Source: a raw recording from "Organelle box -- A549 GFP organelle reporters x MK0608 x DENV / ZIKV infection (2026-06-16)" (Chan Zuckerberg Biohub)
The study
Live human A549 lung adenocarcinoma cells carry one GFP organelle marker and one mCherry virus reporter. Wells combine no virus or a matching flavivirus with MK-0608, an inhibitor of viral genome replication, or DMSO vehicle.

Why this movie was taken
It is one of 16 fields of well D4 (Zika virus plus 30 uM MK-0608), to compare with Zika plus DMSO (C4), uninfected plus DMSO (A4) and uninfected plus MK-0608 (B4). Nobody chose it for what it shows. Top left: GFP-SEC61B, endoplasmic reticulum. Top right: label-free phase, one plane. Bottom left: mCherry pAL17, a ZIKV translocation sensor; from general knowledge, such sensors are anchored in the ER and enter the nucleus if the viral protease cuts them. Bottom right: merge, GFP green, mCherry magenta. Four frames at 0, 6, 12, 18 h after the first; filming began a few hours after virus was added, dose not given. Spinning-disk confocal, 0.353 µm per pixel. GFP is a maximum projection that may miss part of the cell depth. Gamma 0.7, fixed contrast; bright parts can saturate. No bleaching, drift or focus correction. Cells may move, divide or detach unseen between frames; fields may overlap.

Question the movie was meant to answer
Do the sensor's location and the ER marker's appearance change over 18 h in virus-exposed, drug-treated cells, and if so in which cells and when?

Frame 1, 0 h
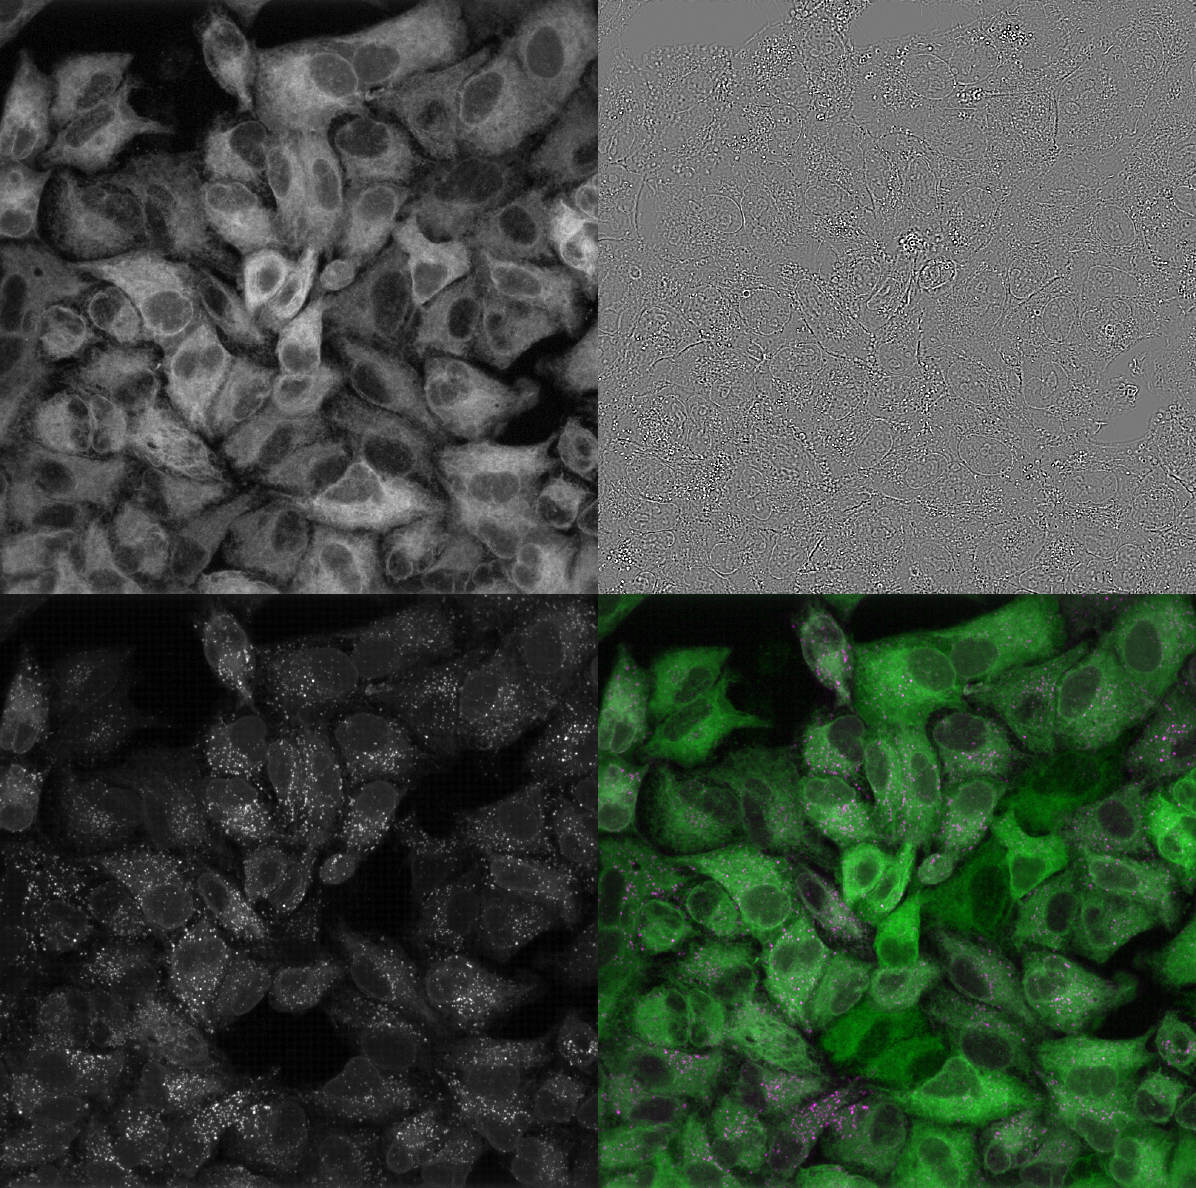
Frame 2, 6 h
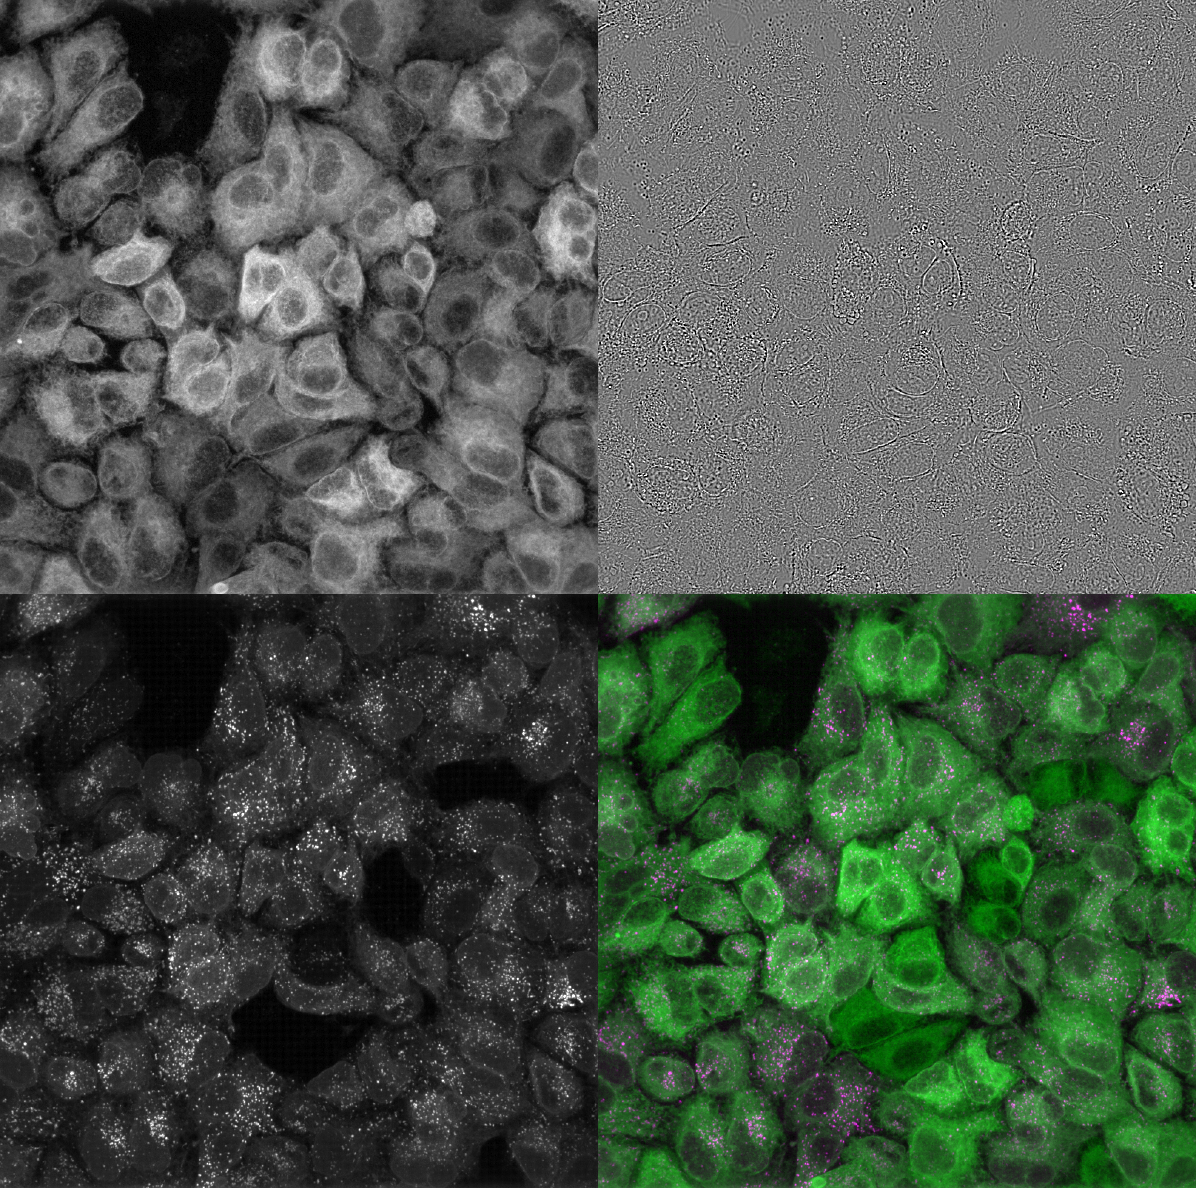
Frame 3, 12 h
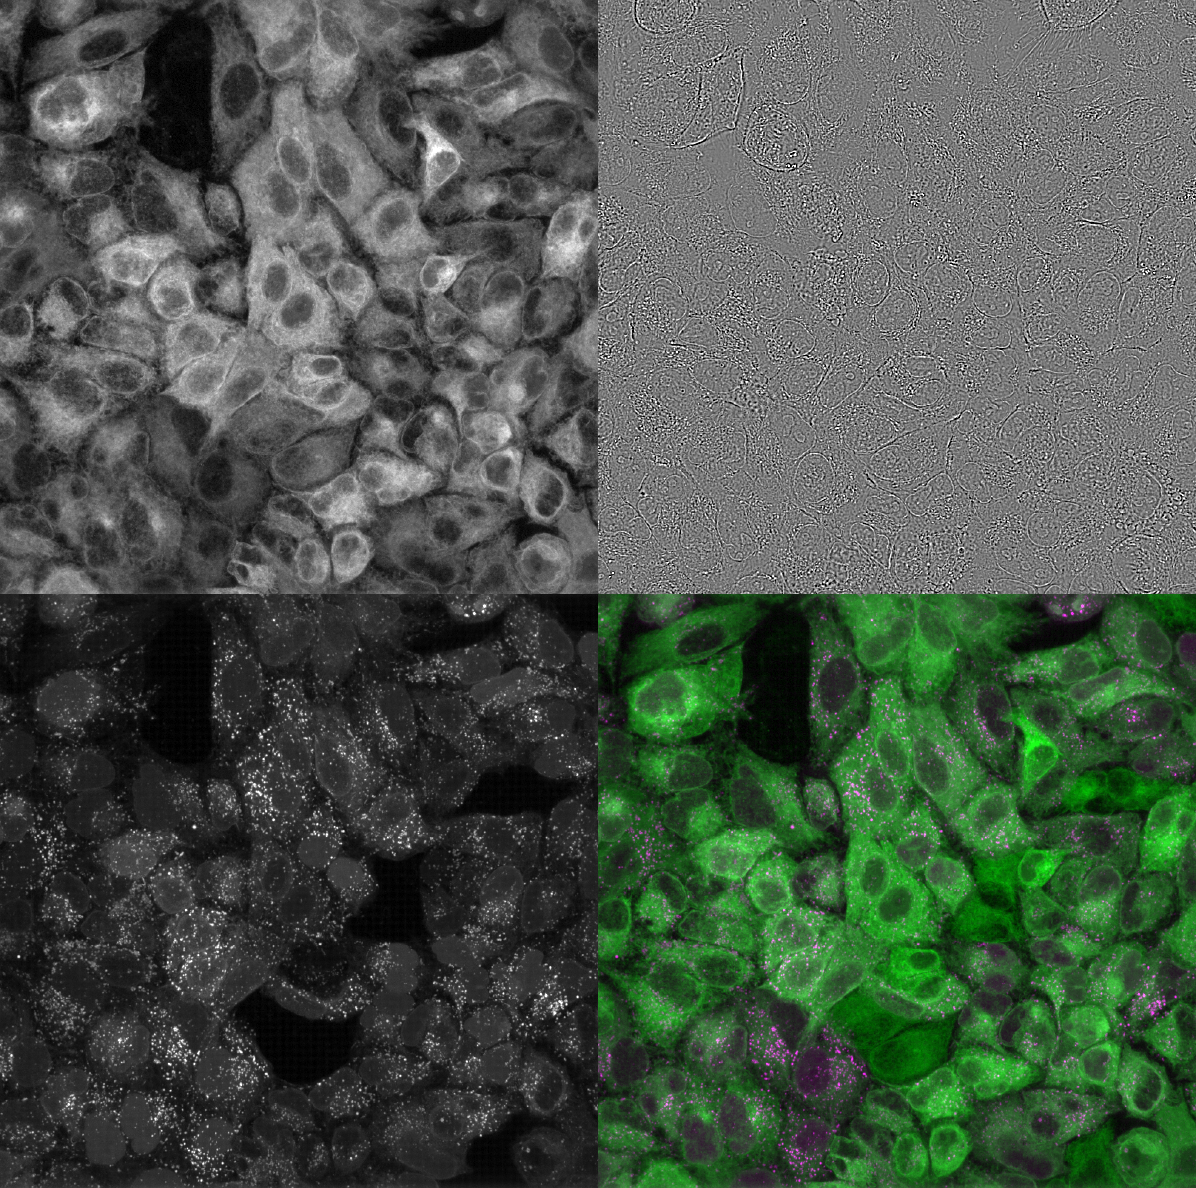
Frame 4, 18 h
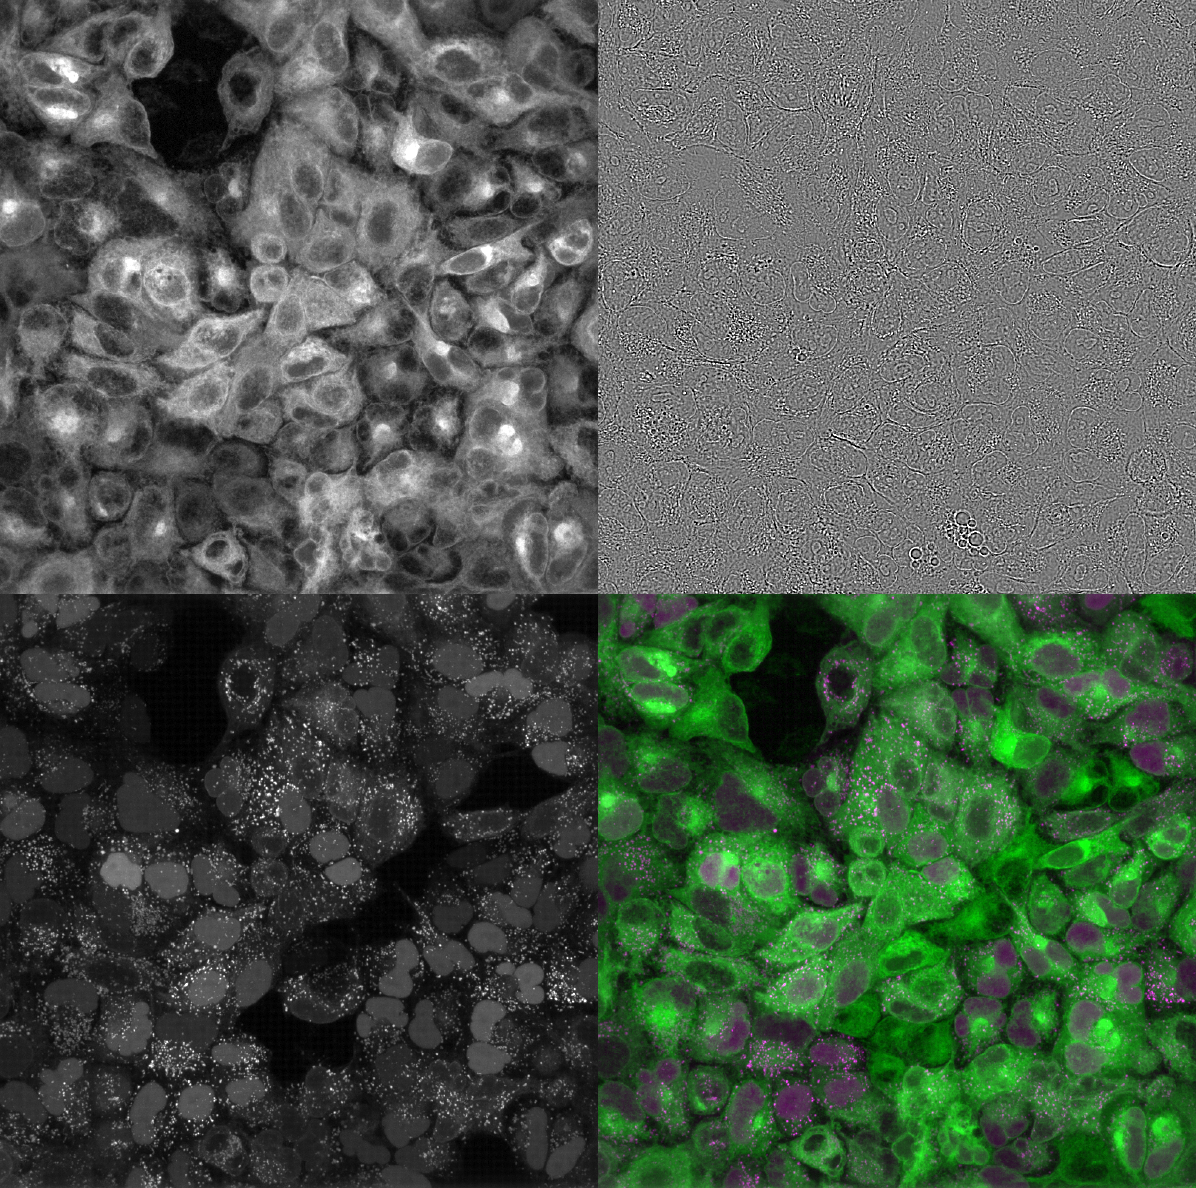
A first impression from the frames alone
Late, patchy sensor release and ER compaction despite MK-0608. Smooth mCherry fills a subset of nuclei at 12 h and about 50 or more at 18 h, and many cells pack SEC61B beside the nucleus by 18 h. If the sensor works as described, viral NS2B-NS3 accumulates although the polymerase inhibitor is present. The absence of both changes in the uninfected drug control, as recorded in the notes, argues against a drug effect alone. Breakthrough could reflect incomplete conversion of the nucleoside to its active triphosphate, drug loss, late dosing or high virus input; these are inferences. Whether the 18 h cells are first-round infections that were slowed or second-round spread is open.

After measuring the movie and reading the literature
Zika signs appear late despite antiviral drug
In two fields of one well of human lung cells given Zika virus plus a drug that blocks copying of the viral genome, a sensor for a viral enzyme still filled many nuclei and the endoplasmic reticulum still bunched up beside nuclei, about six hours later than in two fields of one untreated infected well; whether the drug caused the delay is untested.

What is not tested comes first. There is one well per condition, so these movies cannot show that the drug causes the delay. No viral protein or RNA was measured, so protease activity is inferred. No test separates first-round from second-round infection.

Zika makes its proteins as one chain that its protease, NS2B-NS3, helps cut. The red sensor is expected to sit on the endoplasmic reticulum (ER) and reach the nucleus once cut. MK-0608 blocks genome copying and should keep protease scarce.

The observation holds. In the main field filled nuclei number 0, 1, 9 and 54 at 0, 6, 12 and 18 h; in a second field of the same well 0, 2, 14 and 49. The eye agrees. Uninfected fields, with and without drug, give 0 to 4 detections per frame, which are puncta-rich areas. Bright ER bodies beside nuclei appear by 18 h in both drug-treated infected fields and not in the uninfected drug field.

Two Zika plus DMSO fields change sooner, with 33 and 56 filled nuclei at 12 h. Per 100,000 pixels of cell area, the drug-treated fields reach 15.6 and 13.9 at 18 h; the vehicle fields reach 12.2 and 16.1 at 12 h. The lag is about one 6 h frame, and nuclear brightness agrees. The nucleus-to-ring ratio suggests a longer lag, but more signal remains outside nuclei in the drug-treated well, so I do not rely on it.

Other measurements went against the reading. Filled nuclei did not favour the lower half at 12 h (4 of 9). ER hotspots were no more common beside filled nuclei than by chance, in a test that also failed in obvious cases. The bright-GFP area was as high in uninfected cells at 0 h as in treated infected cells at 18 h; the ER claim rests on shape and trend.

Could processing produce it? GFP is a maximum projection, and how mCherry was flattened is not stated. Rounding or stacking of cells could brighten GFP near nuclei, so ER bunching is the weaker part. It could not create flat nuclear plateaus in infected wells only. Contrast is fixed and saturation below 0.2% in D4. With four frames the lag is coarse.

The best reading is slowed, mostly first-round infection under incomplete inhibition, about 65%. In Vero cells the effect is graded (1.7 log10 at 22 µM), although antigen nearly vanished at 11 µM (PMC4862633, the nearest paper). Protease-released sensors and ER clustering are known. Only the live timing under this drug was not found in print. All 16 fields per well, replicate wells, a drug dose series and NS3 staining would settle it.

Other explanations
(1) Well effect (dose, start time or density differs between C4 and D4; drug does little): about 25%. For: one well each; breakthrough is greater than antigen data in Vero predict; D4 reaches C4's 12 h density by 18 h. Against: both D4 fields lag both C4 fields, including dense C4_11, and the lag survives normalising for covered area.
(2) Second-round spread gives most 18 h cells: about 5%. Against: timing argument; not tested.
(3) Cleavage from input genomes alone, no replication: about 4%. For: incoming RNA can be translated. Against: the rise is late and steep, nuclear brightness reaches C4's 12 h level, and ER remodels; PMC10754076 finds ER compartments rise in step with viral RNA.
(4) Drug toxicity, reporter leak, phototoxicity or crowding without virus: <1%. 0-1 object with ratio >2 per frame in B4_4 and A4_6.
(5) Projection, display or segmentation artefact: <1% for the filling. See full report.

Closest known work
NEAREST: PMC4862633 (opened): same drug and virus, Vero cells, MOI about 1. Graded inhibition, partial at 22 µM; drug could be added up to about 10 h after infection without much loss; delays disease in mice. Differs: bulk RNA, titre and fixed antigen; no live timing per cell, ER marker or A549. Left as new: only the live, hours-scale timing of sensor release and ER bunching with the drug present.
PMC9640912 (opened): ER-anchored sensor released by viral protease, filmed live; nuclear signal from about 8 h and half-maximal at about 14 h after dengue infection, correlated with perinuclear ER intensity. Differs: dengue, U2OS; no polymerase inhibitor in the passages read.
PMC10754076 (opened): Zika concentrates ER into perinuclear compartments containing NS3, in step with viral RNA; bortezomib and a fatty-acid synthase inhibitor disrupt them. Differs: HeLa, no nucleoside, no sensor.
PMC12928577 (opened): MK-0608 active against DENV2 in A549 at MOI 2, 2 h pretreatment, 24 h endpoint. Differs: dengue, fixed endpoint; A549 IC50 is in a supplement I could not read.
PMC7708840 and PMC5697845 (abstracts only): Zika-induced dense ER matrices; a dengue protease sensor using nuclear Cre.

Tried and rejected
First detector: 3/0/7/43 in the main field and 37 and 54 in C4 at 12 h; replaced because it took puncta-rich cytoplasm for nuclei and lost lobed nuclei. It gives the same order of events.
Ratio-based lag of up to about 11 h: dropped as the headline, because absolute nuclear brightness gives about 6 h.
Count-based lag of 2-6 h: replaced by area-normalised counts, because C4_8 is sparse.
Relative ER-blob measure: starts high at 0 h in several fields; only its trend helps.
ER hotspots beside filled nuclei versus shifted positions: no excess in D4 (0.65 vs 0.69; 0.61 vs 0.66), and none clear in the obvious C4 fields (0.91 vs 0.83; 0.91 vs 0.91). The test failed its positive control; coupling of the two changes in the same cell is therefore unproven.
Fraction of all cells filled and single-cell tracks: not measured; 6 h gaps and crowding prevent reliable tracking.
Bright objects at 6 h in D4_8 (1, ratio 1.83) and in uninfected fields count as false positives.

